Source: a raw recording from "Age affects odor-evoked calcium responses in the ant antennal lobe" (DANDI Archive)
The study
The authors image odour-evoked calcium signals in the antennal lobe of living clonal raider ants (Ooceraea biroi) and ask whether odour coding differs between young, nurse-like ants (about two weeks old) and older, forager-like ants (about two months old). Ants received five general odorants and two alarm pheromones, at 3% or 48% in paraffin oil, or the solvent.

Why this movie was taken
It is one recording of many in that comparison, not chosen for what it shows. A 61-day-old worker was given 48% 4-methyl-3-heptanol (alarm pheromone), triggered from 2.4 to 7.4 s. GCaMP6s reports calcium in Orco-positive olfactory sensory axons in the glomeruli. Right antennal lobe, up lateral, right anterior; the picture may be rotated or mirrored. Top row: mean of 4 planes 25-70 µm deep; bottom row: 85-130 µm; glomeruli outside these planes are missed. Left: fluorescence. Right: dF/F against the first 3 volumes (dark grey no change, brighter a rise, black a fall). Two-photon, 40 volumes 1.21 s apart, 0-47.18 s; 0.385 µm per pixel. Only x-y alignment was applied: depth shifts can cause flicker or mottling, and bleaching can cause slow dimming.

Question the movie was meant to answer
Does calcium in the sensory axons change around the odour presentation, and if so where, when and for how long?

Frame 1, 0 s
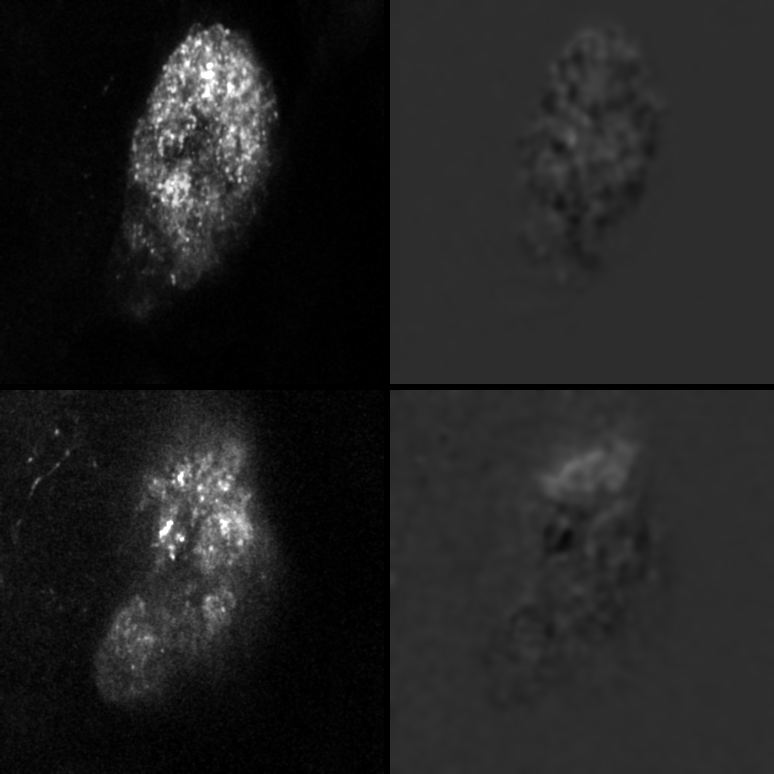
The antennal lobe here is waiting at rest, before any odour arrives. Each olfactory sensory neuron in the antenna sends its axon into this lobe, where axons that generally share a receptor type converge on a glomerulus and synapse onto projection neurons and local interneurons. Odour binding to receptors built with the Orco co-receptor depolarises the neuron; spikes open calcium channels in its terminals, driving transmitter release and brightening GCaMP6s. The signal therefore reports input to the lobe, not its output. Clonal raider ants have about 500 glomeruli, and the test is which of them this old worker's alarm pheromone recruits.

Resting GCaMP6s fills the superficial neuropil densely with bright puncta, probably axon branches and boutons, while the deeper planes show separate clusters and a large rounded, dimmer compartment at the medial end. Most of the neuropil sits near baseline with fine mottling. One deep patch at the lateral end is already raised over a broad area, about 2.4 s before the trigger, so it cannot be an evoked response. Because this volume is part of its own baseline, the patch must be brighter now than in the next two volumes on average: either spontaneous calcium that is subsiding, or a depth shift, which the dark spot beside it makes plausible.

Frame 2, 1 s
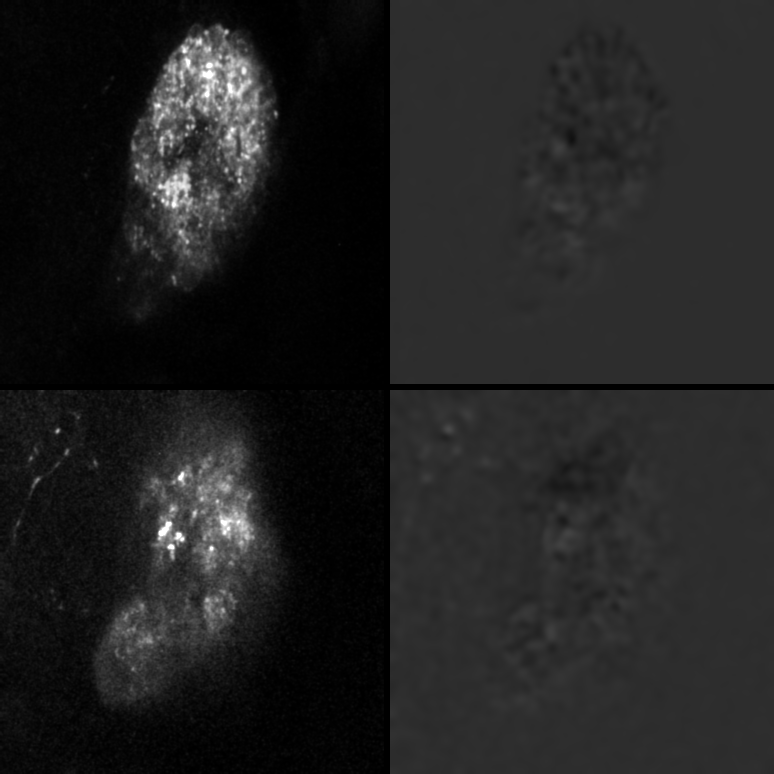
The antennal lobe is still at rest, about 1.2 s before the trigger, and no glomerulus shows a sustained rise in sensory-axon calcium. The raised lateral patch in the deep planes has gone within one volume and now sits slightly below baseline. That undershoot need not mean inhibition, since the bright first volume inflates the baseline the patch is measured against.

A depth shift now looks more likely than a subsiding burst of spontaneous firing. The dark area beside the patch has recovered too, the brightest deep axon profiles have changed from an elongated shape into several separate puncta, and a thin fibre outside the lobe, on its posterolateral side, has become more continuous. Brain movement would change all of these together. GCaMP6s also usually decays slowly, so a strong, broad calcium signal would probably leave some residue after 1.2 s, although a weak one could fade. An odour response should therefore outlast a single volume and follow the trigger.

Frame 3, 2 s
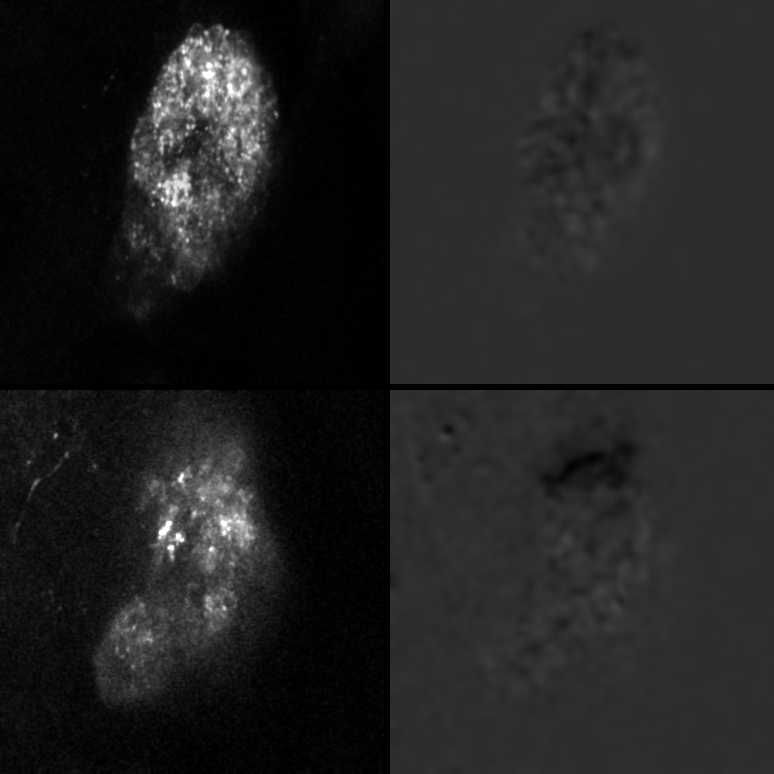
The sensory axons show no odour-evoked calcium rise yet. This volume falls at about the trigger, and the pheromone probably still has to travel to the antenna and be transduced. The superficial planes, the deep clusters and the medial compartment keep only low mottling around baseline.

The one clear change is a further fall at the lateral end of the deep planes, along a curved band. Odour-driven inhibition is unlikely, because this decline began before the trigger and the band's depth partly reflects a baseline raised by the bright first volume.

Uneven tissue movement remains the better explanation. The band has a sharp, edge-like outline, and the fibre outside the lobe has slid about 1.4 µm medially since 1 s although the lobe itself has stayed in register. A spontaneous calcium signal subsiding over two volumes is still possible for the patch. The fibre is also about a quarter dimmer than at 1 s, which could be a small focus change or calcium falling within it.

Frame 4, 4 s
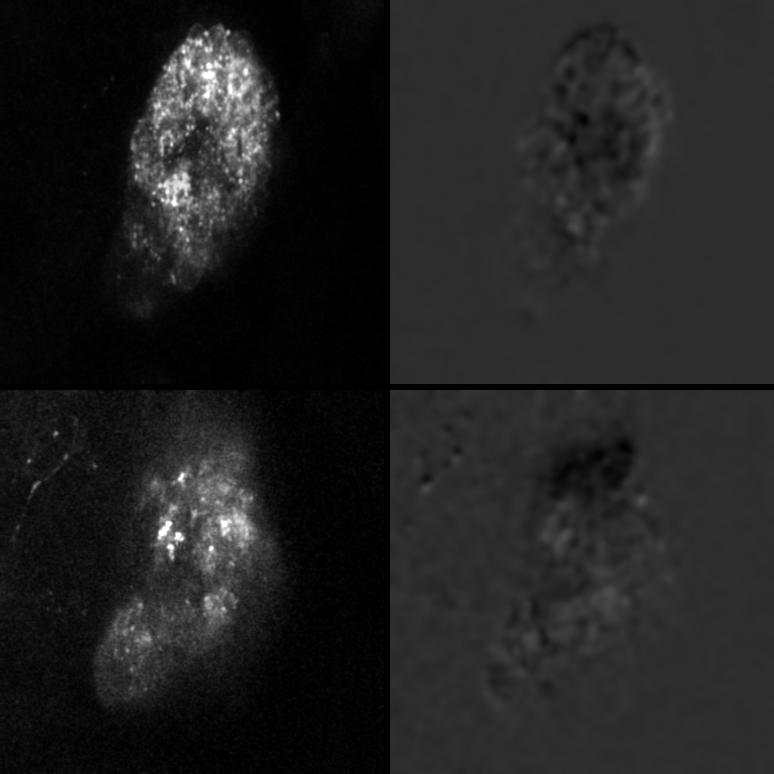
The sensory axons still show no clear response about 1.2 s after the trigger. Two deep clusters brighten faintly, by roughly 10%: the brightest profiles on the posterior side and a rounder group nearer the medial compartment. Weak calcium entry as the first pheromone reaches the antenna would look like this, but the rises barely exceed the mottling.

Movement is a strong rival. The fibre outside the lobe carries paired spots, darker laterally and brighter medially, as expected from a slide of more than 1 µm medially while the lobe stayed in register. The pairing shows displacement whatever calcium the fibre itself holds. Similar light-dark pairing appears in the medial compartment, and the superficial lobe darkens centrally while its anterior rim brightens slightly.

The lateral deep fall has widened from a band into a patch. Because it began before the trigger and is spreading amid these signs of movement, I favour tissue moving out of these planes over a subsiding calcium signal or odour-driven inhibition. Evoked input should strengthen in the same clusters while the odour lasts.

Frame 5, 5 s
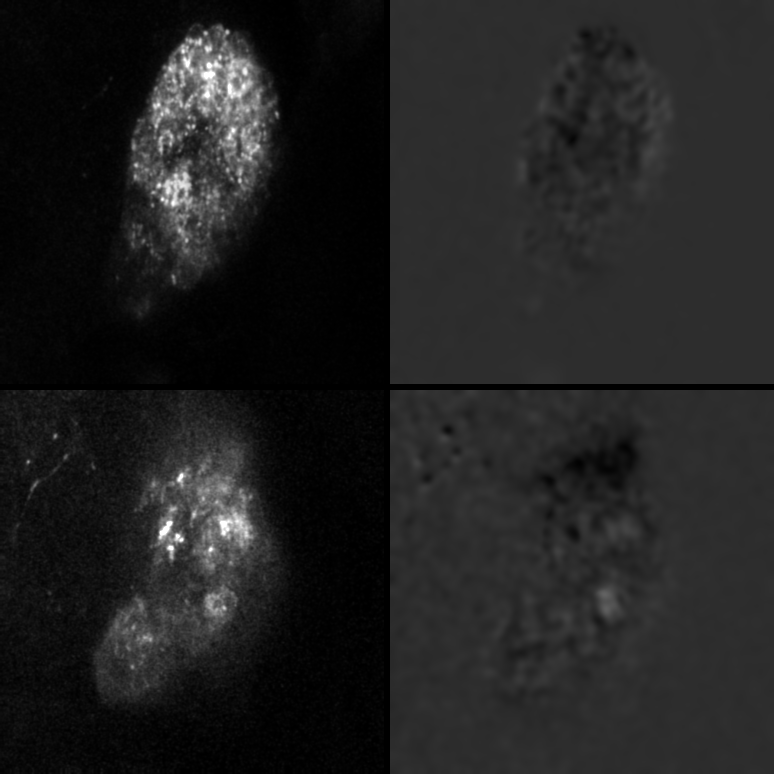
One deep glomerulus-like cluster of sensory axons is now the best candidate for pheromone-evoked input, about 2.4 s after the trigger. The rounder group on the anterior side, near the medial compartment, has gone from a diffuse brightening to a compact rise confined to the cluster. That fits axons sharing a receptor firing together and admitting calcium into terminals in one glomerulus.

The posterior profiles fail the same test: their faint rise has gone and small dark spots replace it, so I now read that rise as movement. A more lateral anterior cluster is weakly raised, too little to count yet.

Movement still limits confidence. The fibre outside the lobe keeps its dark spots, the lateral deep fall persists with a more broken outline, and the candidate's rim looks sharper, as a focus change could produce. The superficial neuropil shows only mottling and modest darkening, so any response is local. Persistence in this cluster would strengthen the case.

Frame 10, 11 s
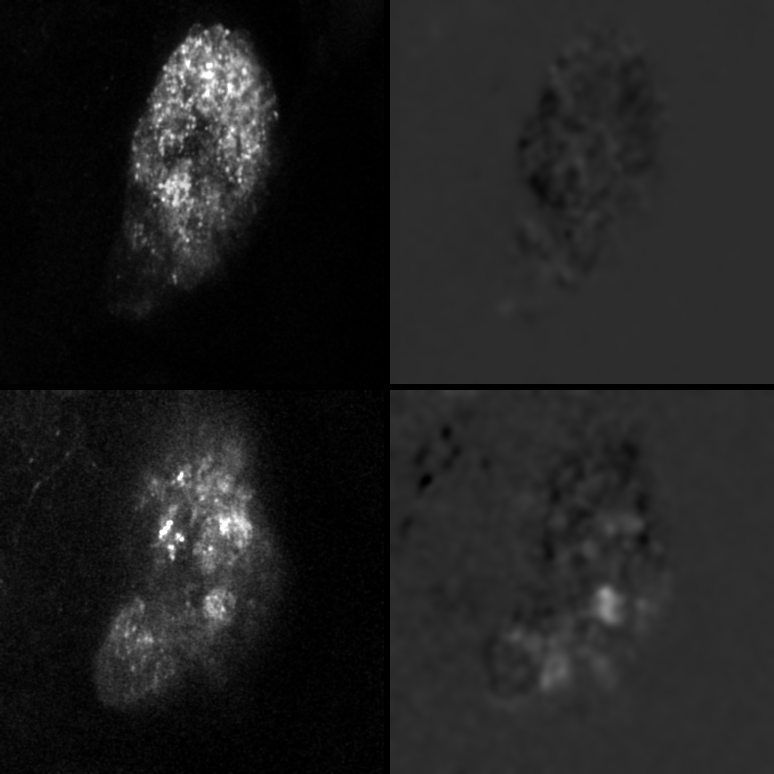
The sensory axons of the candidate glomerulus now give a convincing response to the alarm pheromone. Their calcium rise strengthened from 5 s, reached about 40% above baseline by 8 to 10 s and stands near 45% at 11 s, some 3.5 s after the odour trigger ended, while the neuropil around it rose only about 10%. A second rise appeared abruptly at about 6 s, at the anterior margin of the medial compartment, and has persisted. It is a compact patch whose light gain is smaller, but relative to its own dim resting signal it has risen by about as much. Fainter rises lie anterior to both. The superficial neuropil shows no comparable rise, so the input visible here is sparse and deep.

Persistence after the trigger probably reflects lingering odour, continued receptor firing, or slow calcium clearance and GCaMP6s decay; these frames cannot separate them.

The lateral fall vanished abruptly, giving way to a brief ring-like rise at 10 s, while the posterior profiles darkened and recovered. That supports movement for those changes. The fibre outside the lobe has faded to about a third of its brightness at 1 s. In another recording of this ant the same fibre lit up after isopropanol and then faded at a similar pace, so falling calcium is a better explanation here than steady drift. The fading began before this odour arrived.

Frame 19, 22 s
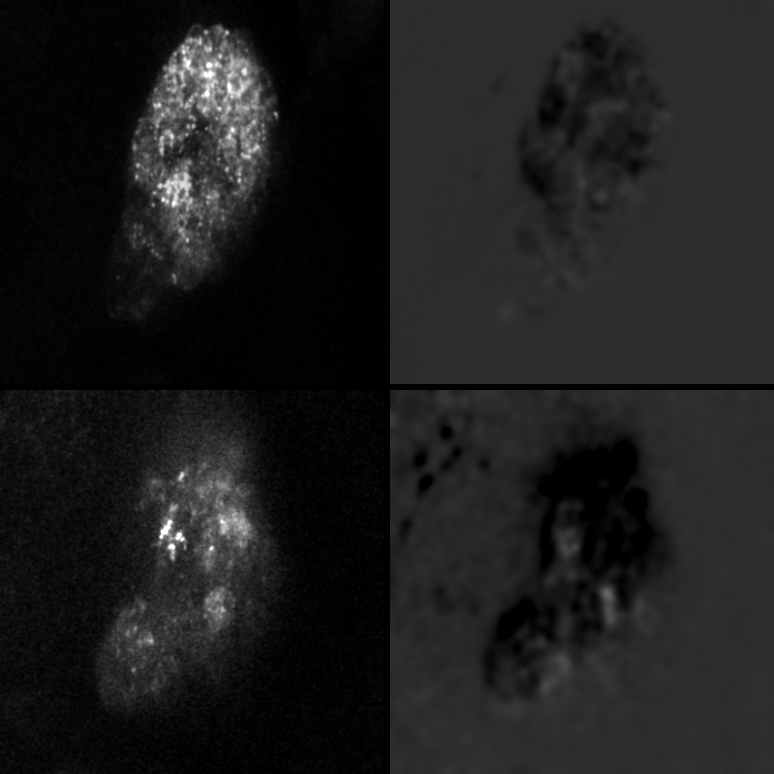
The candidate glomerulus's sensory axons reached their strongest calcium signal in this interval, about 50% above baseline at 13 to 15 s, some 6 to 7 s after the odour trigger ended. The cluster beside the medial compartment peaked at the same time, and a dim cluster just anterior to the candidate rose clearly, with a fainter rise anterior to the second cluster. Calcium that still climbs so long after the trigger needs continuing input, so lingering pheromone or continued receptor firing is more likely than GCaMP6s decay alone.

Brain movement then interrupts the record. At 17 to 18 s nearly the whole lobe lost about a third of its signal, superficial and deep together, while its texture altered; by 21 s most of it had recovered. Input lost across so many glomeruli would not reshape the tissue, so displacement explains this better than inhibition. The deep lateral neuropil and medial compartment have now fallen again while the superficial layer is little changed, perhaps because the planes are scanned at different moments. Muscle contraction in the head probably drives it, but whether the pheromone prompted it is unknown.

Between these falls, at 19 to 21 s, the candidate was still raised by about 39% and then 19%, so decay has probably begun. Its present narrowing to a streak coincides with movement and is not reliable evidence.

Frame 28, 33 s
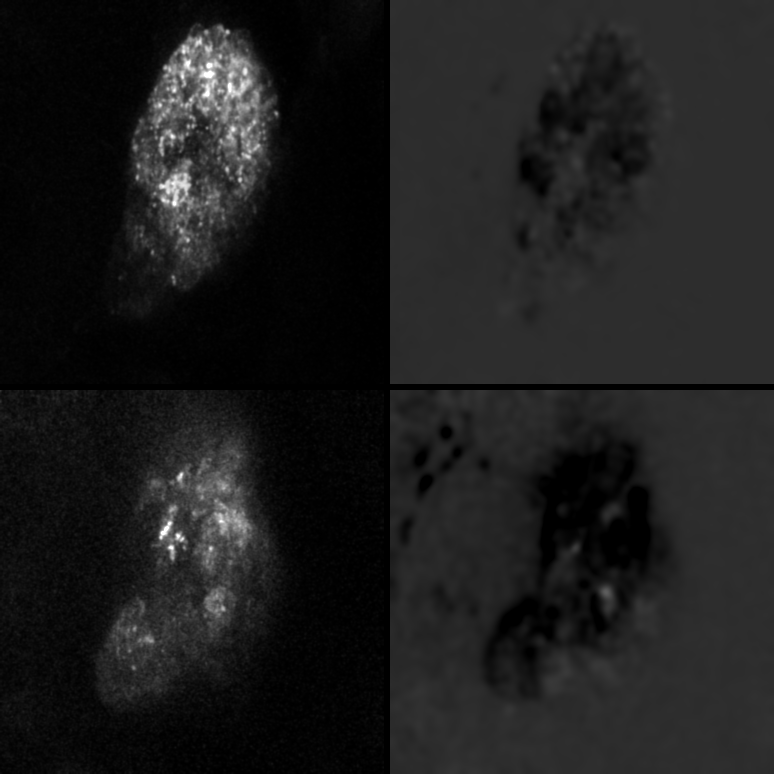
The candidate glomerulus's sensory axons are losing their pheromone-evoked calcium, but only slowly. Between lurches they stayed about 20% above baseline at 24 to 27 s, and in the settled volumes at 30 and 31 s, some 23 to 24 s after the trigger ended, a compact rise of 10 to 15% remains while the surrounding neuropil is below baseline. The decline is genuine, since it continues across recovered volumes. The cluster beside the medial compartment has fallen to a similar small rise, and the dim cluster anterior to the candidate is still raised. Lingering odour or slow receptor shut-off could sustain these remnants, though an incomplete return of the tissue may contribute.

The brain lurched twice more. Deep signal had begun to fall at 22 s, and at 23 s the whole lobe jumped anteriorly by several micrometres, darkening within while its anterolateral rim brightened. The sequence repeated when deep signal collapsed at 28 s and the superficial lobe jumped at 29 s. Both mostly recovered in the next volumes. This leading-edge pattern means displacement, probably muscle-driven, rather than inhibition. The deep layer has partly fallen again at 33 s while the superficial layer stays only mildly dim, so this fall is probably movement too.

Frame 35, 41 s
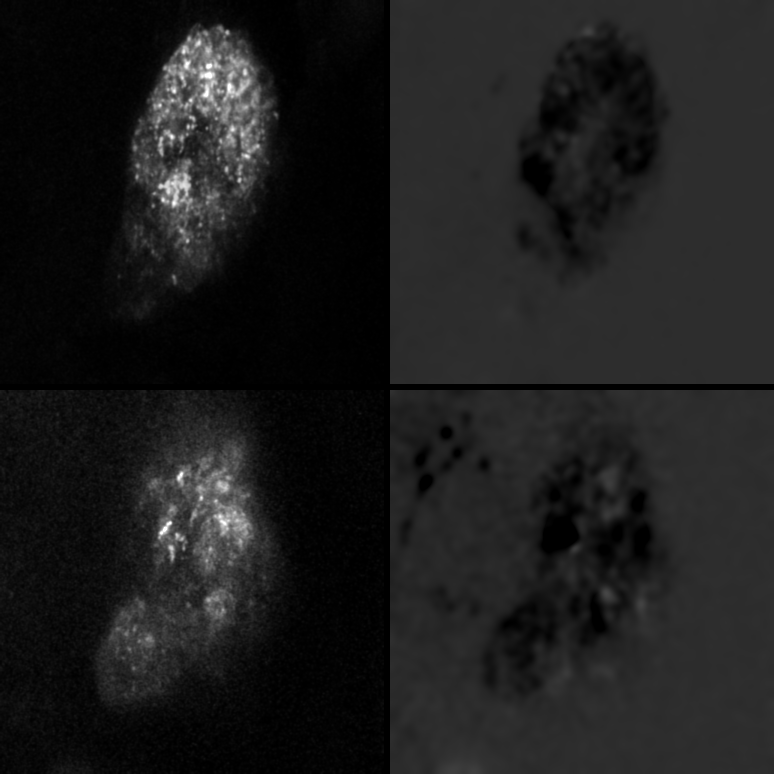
The pheromone-evoked calcium in the candidate glomerulus's sensory axons has almost gone, about 34 s after the trigger ended. A faint bright spot remains at 40 and 41 s, far below the level at 11 s, but it now sits beside a dark crescent. That light-dark pairing means a small tissue offset could account for the remnant, so I would not call it continued receptor input.

The brain lurched twice more. At 34 s both layers lost about half their signal and the whole lobe jumped anteriorly; the superficial layer was still displaced at 35 s and had returned by 36 s. The deep layer fell again at 38 s, the lobe jumped at 39 s, and most signal returned by 40 s. Each episode begins with a fall in the deep layer, at about 17, 22, 28, 33 and 38 s, and a jump usually follows one volume later. Spacing of roughly 5 s suggests a recurrent muscle or haemolymph-pumping rhythm rather than a single reaction to alarm pheromone, though sampling every 1.21 s could alias a faster one.

The deep lateral neuropil fell further at 34 s and reversed by 36 s, supporting movement. The bright posterior axon profiles stay reduced and the superficial neuropil is patchily dimmer, probably from incomplete return plus bleaching.

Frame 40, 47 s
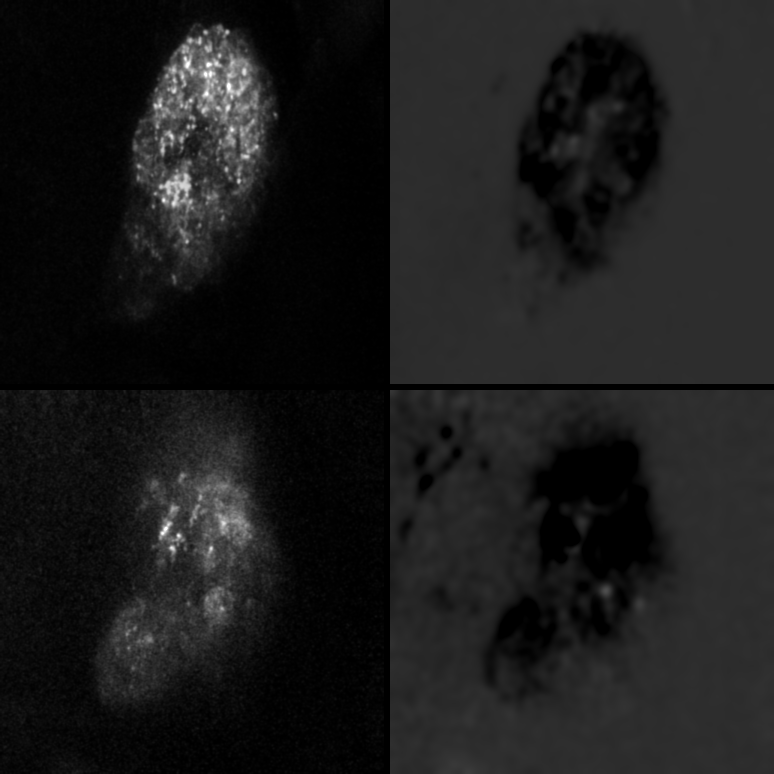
The antennal lobe ends the recording dominated by movement, with no new pheromone-evoked calcium. Deep signal fell at 42 s, most of it returned by 44 s, and it fell again at 47 s in nearly the same pattern. Neither fall has yet been followed by a jump of the whole lobe, so these are milder episodes than those at 34 and 39 s. Between the falls, deep lateral puncta brightened for three volumes and then vanished, as expected if axons were carried into and out of the imaged planes; a spontaneous calcium burst is less likely.

These falls continue the roughly 5 s rhythm, now over seven episodes. Muscle or haemolymph pumping could drive it, though one volume per 1.21 s could alias a faster rhythm.

The candidate glomerulus keeps only a small bright spot beside a dark crescent, more consistent with offset than with input. The best-supported odour response remains its slow rise from about 5 s, peaking at 13 to 15 s and decaying over tens of seconds; its exact end is hidden by movement and incomplete return of the tissue.

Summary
Orco-positive sensory neurons carry odour signals from the antenna to glomeruli, where calcium entering their terminals drives transmitter release and brightens GCaMP6s. The lobe was mostly quiet before the trigger at 2.4 s. A raised deep lateral patch at 0 s had gone by 1 s and cannot be evoked.

One deep, rounded glomerulus-like cluster near the medial compartment gained calcium from about 5 s, reached about 45% above baseline at 11 s, peaked near 50% at 13 to 15 s and declined over tens of seconds. A second cluster, at the anterior margin of that compartment, rose abruptly at about 6 s and followed the same course; it is dimmer, but its rise relative to rest was similar. A dim cluster anterior to the first also rose, peaking at about 15 s. The superficial layer showed no comparable rise, so the visible recruitment was sparse.

From about 17 s the brain moved repeatedly, about every 5 s. The lobe jumped anteriorly at 23, 29, 34 to 35 and 39 s, and the kymograph through the superficial lobe shows central rises flanked by falls at those times. These paired changes fit displacement better than glomerular activity or inhibition. By 47 s movement and probably bleaching dominated.

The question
Partly answered. Sensory-axon calcium very probably rose around the odour in one deep cluster. The rise was absent at 2 s, compact at 5 s, strongest at 13 to 15 s, about 20% at 24 to 27 s, 10 to 15% at 30 to 31 s and not separable from tissue offset by 41 to 47 s. Onset, growth and peak all came before the large movements, which makes them the most reliable part. In one recording of the same ant given isopropanol this cluster rose no more than its surroundings. A repeat of the pheromone in this ant, and a trial in another old ant, each showed a long-lasting rise in a deep anterior cluster, although matching glomeruli between recordings is uncertain. No solvent trial was compared. The second rise is less specific, because the same place also brightened after isopropanol. The end of the response is unresolved, and glomeruli outside the planes were missed. The later widespread falls should not be read as inhibition.

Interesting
1. *Response outlasting the trigger.* The candidate's calcium was still climbing some 6 to 7 s after the trigger ended and detectable about 23 s after. Lingering odour or prolonged receptor firing could explain the late peak; slow calcium clearance could add to the tail. I am fairly sure of the persistence, but not of its cause. Odour-concentration measurements, antennal recordings and motion-corrected repeats would separate these.

2. *Delayed, rhythmic movement.* The movements were absent for the first 16 s, so they look like a bout that began during recording. A fall in the deep layer usually came one volume before a jump of the whole lobe. Two similar jumps about 5 s apart occurred near the end of this ant's isopropanol trial, and none in the other two pheromone trials examined, so a specific link to alarm is unlikely. I am confident of the movement, but its muscle or haemolymph source is a guess. Faster imaging with muscle recordings would test it.

3. *Activity outside the lobe.* A thin fibre posterolateral to the lobe faded smoothly from about 1 s and had almost gone by 17 s. The same fibre brightened after isopropanol in this ant and then faded at a similar pace, so here it was probably losing calcium from earlier activity. My confidence is moderate, since it also slid slightly at 2 to 4 s. The order of the trials and the fibre's origin are unknown; tracing it and recording longer before the odour would test this.

